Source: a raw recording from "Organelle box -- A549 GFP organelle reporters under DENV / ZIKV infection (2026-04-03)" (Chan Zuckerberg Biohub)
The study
Live A549 human lung adenocarcinoma cells, each well carrying one GFP-tagged organelle marker, were imaged in 3D on a spinning-disk confocal in two uninfected wells, a Dengue-virus well and a Zika-virus well.

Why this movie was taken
It is one field of many in a survey of organelle markers under infection, not chosen for what it shows. This is well C4, given Dengue virus; no channel reports which cells are infected and no dose is given. Left panel: GFP-tagged RPL36, a marker for ribosomes, as a maximum projection that may not span the whole cell depth, shown with gamma 0.7; the brightest parts can saturate. Right panel: label-free phase of the same field, one plane, reconstructed from brightfield. There are only 4 frames, at 0, 6, 12 and 18 h after the first; filming began a few hours after virus was added. Scale 0.352 µm per pixel. Cells can move, divide or detach unseen between frames. Contrast is fixed, with no added correction for bleaching, drift or focus. Other movies show further fields of this well, uninfected wells (A4, B4) and a Zika well (D4); fields of one well may overlap and are not independent replicates.

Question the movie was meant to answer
Do the distribution and brightness of the ribosome marker, and the shape and number of the cells, change over 18 h in a Dengue-virus-treated well, or stay the same?

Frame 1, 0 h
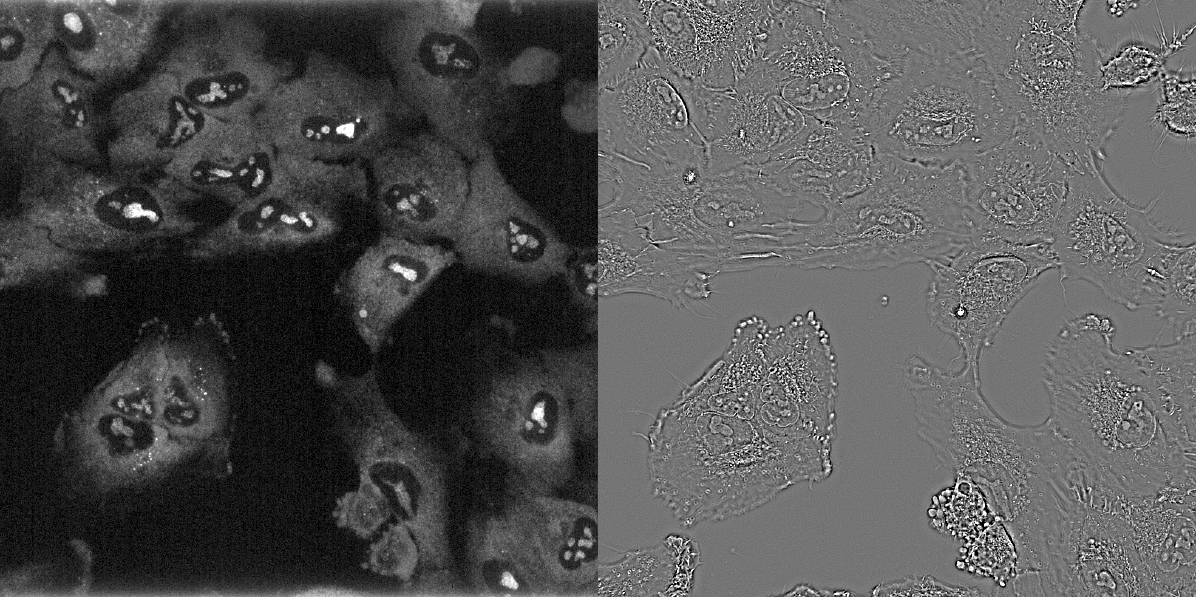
These A549 cells are building and using ribosomes, and GFP-RPL36 marks both ends of that pathway. RPL36 is a large-subunit protein: from other work, it is made in the cytoplasm, imported into the nucleus, assembled with rRNA into pre-60S particles in nucleoli, then exported for translation. The cells show that distribution now, with bright, lobed nucleoli in a dark nucleoplasm and a dimmer, diffuse cytoplasmic pool; the dark nucleoplasm suggests that little tagged protein lingers between assembly and export. Nucleolar brightness and shape vary between cells, perhaps through differences in expression or ribosome production, though the brightest may be saturated.

Dengue virus, a positive-strand RNA virus, has no ribosomes and translates its genome on the host's, largely at the ER. The experiment asks whether exposure alters this ribosome pool or the cells themselves.

Most cells are flat, spread and attached, in a patchy layer with open substrate. An island with three nuclei has beaded margins, and a few of its cells and neighbours carry cytoplasmic puncta of unknown identity. Two compact cells held by fine fibres at the layer's edge lack bright nucleoli and a dark nucleus: GFP fills them evenly, as expected if nucleoli have disassembled at mitosis (PMC11101645), so they are probably dividing. A heavily blebbed pair of round bodies beside one spread cell has GFP at ordinary cytoplasmic brightness, with faintly speckled centres. It could be two daughters finishing division or two dying cells. Neither can be assigned to infection, since infected cells are unmarked.

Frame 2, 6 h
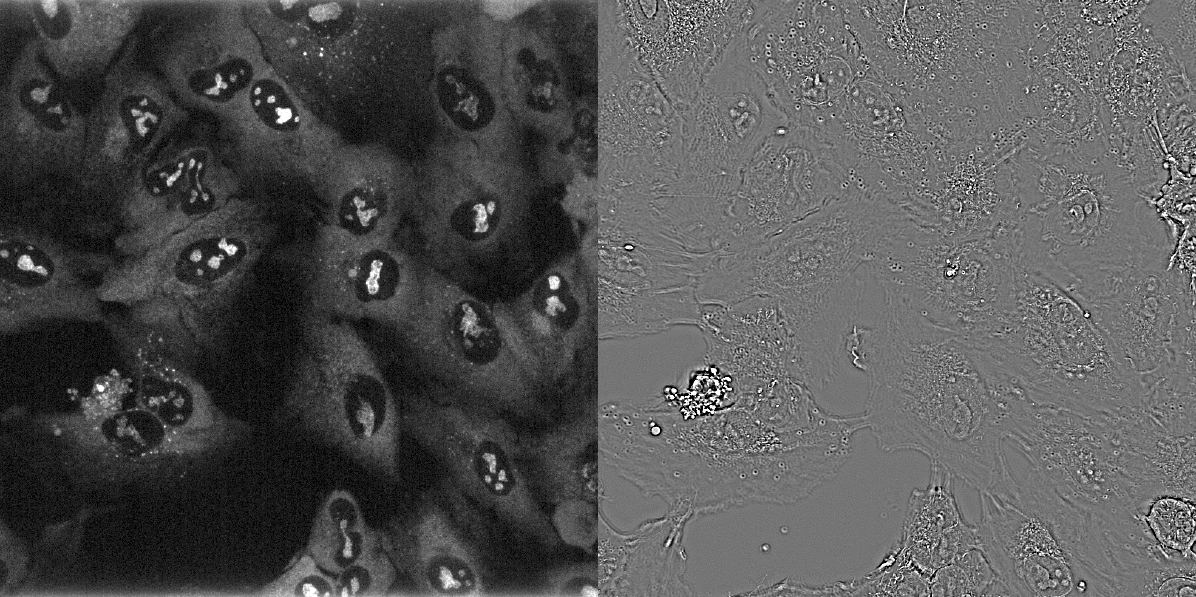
The A549 cells have spread and moved into open substrate while keeping the same ribosome pathway: nucleoli still load with RPL36, the nucleoplasm stays dark and the cytoplasm diffuse, so nothing here suggests a block in assembly or export. One cell, recognisable by its round cytoplasmic body, has flattened; its nucleus is broader and its cytoplasm dimmer, probably because the same ribosomes occupy a thinner layer rather than because they were lost.

The field holds more nuclei, through migration, division or both. Division probably contributes, since the compact and blebbed cells of 0 h had no distinct nuclei, and their places now hold spread cells or none; no single cell can be followed through it. A rounded cell at the right edge, evenly filled with GFP and without bright nucleoli, is probably mitotic, though it could be detaching.

The three-nucleus island has lost its beaded margin and spread toward neighbours. Two nuclei remain clear there, beside a new blebbed mass with GFP-bright puncta, some at the top of the display range. Those puncta set it apart from the earlier blebbed pair, which was only as bright as cytoplasm and has gone from its place. The island's third cell may have died, or debris may have landed there; death cannot be tied to dengue virus.

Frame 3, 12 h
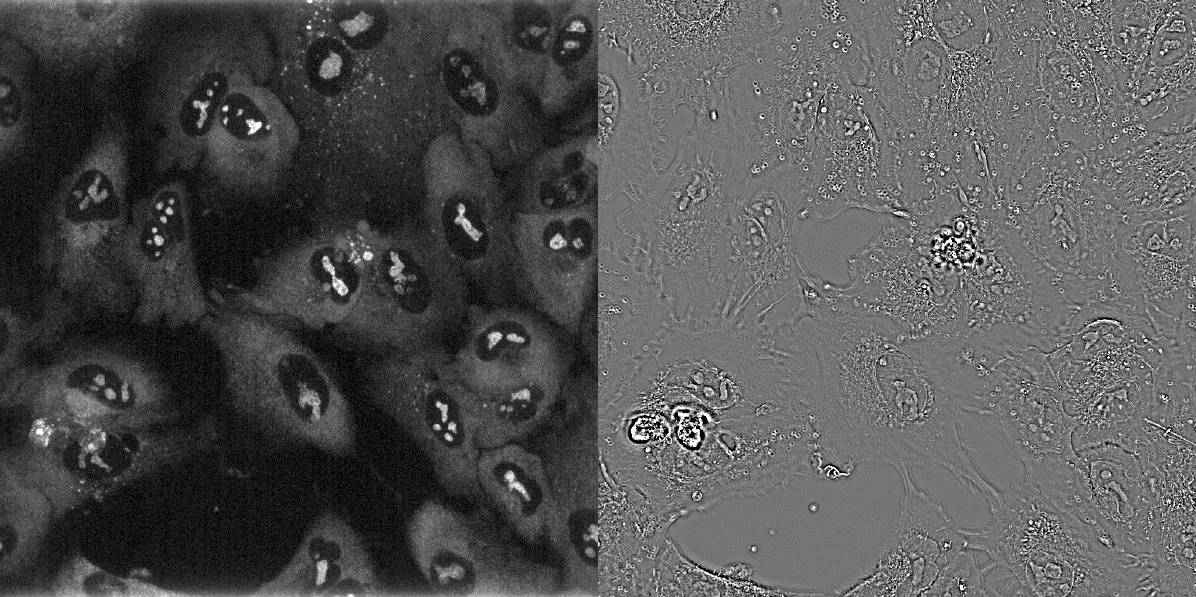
The A549 cells are still making and exporting large subunits while the layer rearranges around them. RPL36 fills the nucleoli, the nucleoplasm stays dark, and the cytoplasm is diffuse with no consistent dimming or clustering. Twelve hours into filming there is therefore no visible field-wide disruption of the ribosome pool, though changes in translation itself would not show here.

Migration is uneven: the upper pair shifted together by roughly 11 µm, while the spindle-shaped cell with its nucleolus at one nuclear end moved about 23 µm toward the island. Neighbours have parted in the centre-left, exposing substrate. Close nuclei at the right could be daughters or overlapping cells, as no division was followed from start to finish. The rounded right-edge cell is no longer evident; it may have divided and respread, or left.

The dying material beside the island now forms two compact GFP-positive bodies, one lying over a nucleus, with two intact nuclei still there. A second vesiculated mass has appeared between two well-spread central cells, probably from another death or drifting debris; infection remains only one possible cause.

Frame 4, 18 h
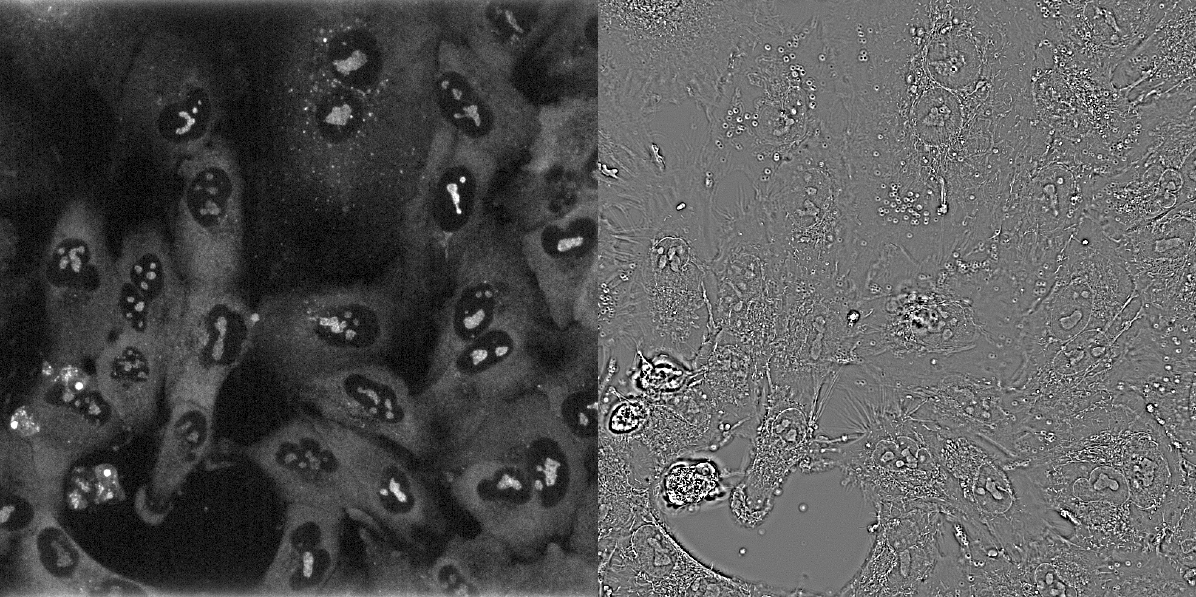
The A549 layer keeps remodelling while its ribosome pathway stays intact. RPL36 still fills nucleoli, spares the nucleoplasm and spreads through the cytoplasm, so 18 h of filming reveals no field-wide block in subunit assembly or export. Cell-to-cell variation persists: some lobed or irregular nuclei carry dimmer nucleoli, but no shared shift suggests a dengue effect. One compact nucleus near the island has a mottled interior with its nucleoli in many small pieces; the cell may be entering mitosis, or its nucleus may be condensing.

Cells have closed the centre-left gap and now form a column running down to the remaining open substrate, the lowest ending in a curled edge, perhaps a ruffle or a retracting margin. One nucleus, recognisable by its two groups of nucleoli, has travelled about 20 µm with its nucleoli in place and narrowed between its lobes, probably deformation rather than division. Nuclei are no scarcer, though cells entering or leaving obscure proliferation.

Death remains local: three compact, GFP-bright bodies now lie around the island and gap. The central mass has lost most of its GFP signal, perhaps through breakdown or engulfment; the nucleus beneath it keeps the nucleolar pattern of a neighbour seen at 12 h, so that cell has survived. Without an infection marker, these deaths cannot be attributed to dengue.

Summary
GFP-RPL36 follows large ribosomal subunits from assembly in nucleoli to work in the cytoplasm, where dengue virus would compete for them. At 0 h, the A549 cells showed bright nucleoli, dark nucleoplasm and a diffuse cytoplasmic pool, and they kept that arrangement through 18 h. A steady-state picture cannot measure how fast subunits are made or used; in other work dengue emptied polysomes from about 18 h after infection (PMC5225315), a change this marker would not show.

The cells themselves changed more. Open substrate fell from about a quarter of the field at 0 h to about a twentieth at 18 h, most of it covered by 6 h, and visible nuclei rose from roughly 20 to the high 20s, then to about 30. Compact, evenly labelled cells without nucleoli at 0 and 6 h were probably dividing. The 6 h intervals make it uncertain which cell is which.

Dying cells or their remains were clear from 6 h: a GFP-positive mass on the island, two compact bodies there plus a central mass at 12 h, and three bright bodies by 18 h. A blebbed pair at 0 h may have been dying or finishing division.

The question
The movie answers this partly. All four frames show RPL36 keeping its nucleolar and cytoplasmic distribution, with no field-wide relocation, and typical nucleolar brightness shows no steady trend. Two uninfected fields look the same. Cytoplasm looks fainter in some broad upper cells at 12 and 18 h, but overall brightness holds, so thinning through spreading is likelier than bleaching or loss. Saturated nucleoli could hide changes at the top of the range.

Cell shape and layout do change: cells spread, mostly by 6 h, then rearrange and close more gaps. Nuclear number rises early, probably through division and migration. The two uninfected fields also spread and fill their gaps, so neither change points to dengue. Death may differ: strongly refractile material, mostly dying bodies by 18 h, grew about 1.6-fold here and 2- to 3-fold in two other fields of this well, but shrank in both uninfected fields. This is suggestive only: infected cells are unmarked, the dose is unknown, fields of one well are not independent, and rounded cells add to the measure.

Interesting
1. A close pair of nuclei shares a broad, dim, puncta-rich cytoplasm at 12 and 18 h, and probably at the top edge at 6 h. It may be one binucleate cell, with ribosomes in lysosomes, aggregates or autofluorescent bodies. Confidence is moderate for the puncta, low for their identity. Membrane and LAMP1 labels, plus an untagged control, would test this.

2. Round, droplet-like bodies become prominent in the phase image of several upper cells from 6 h, and cluster by 18 h. They could be lipid droplets, vacuoles or lamellar bodies. In other work dengue raised lipid-droplet number about threefold in BHK cells at 48 h (PMC2760139), while dengue-induced autophagy depleted their triglycerides (PMC3185800). Ordinary culture could produce them too: small round phase spots also increased in uninfected fields. Confidence is moderate that they increase, low that dengue is involved. A neutral-lipid dye with viral NS3 staining, compared with uninfected wells, would test a link.

3. The central mass is GFP-positive at 12 h; a granular mass in a similar place at 18 h has little GFP and overlies a cell with an intact nucleus. A neighbour may have engulfed and acidified dead material. Confidence is low. Frequent 3D imaging with a pH-sensitive dye would separate engulfment from drift or breakdown.

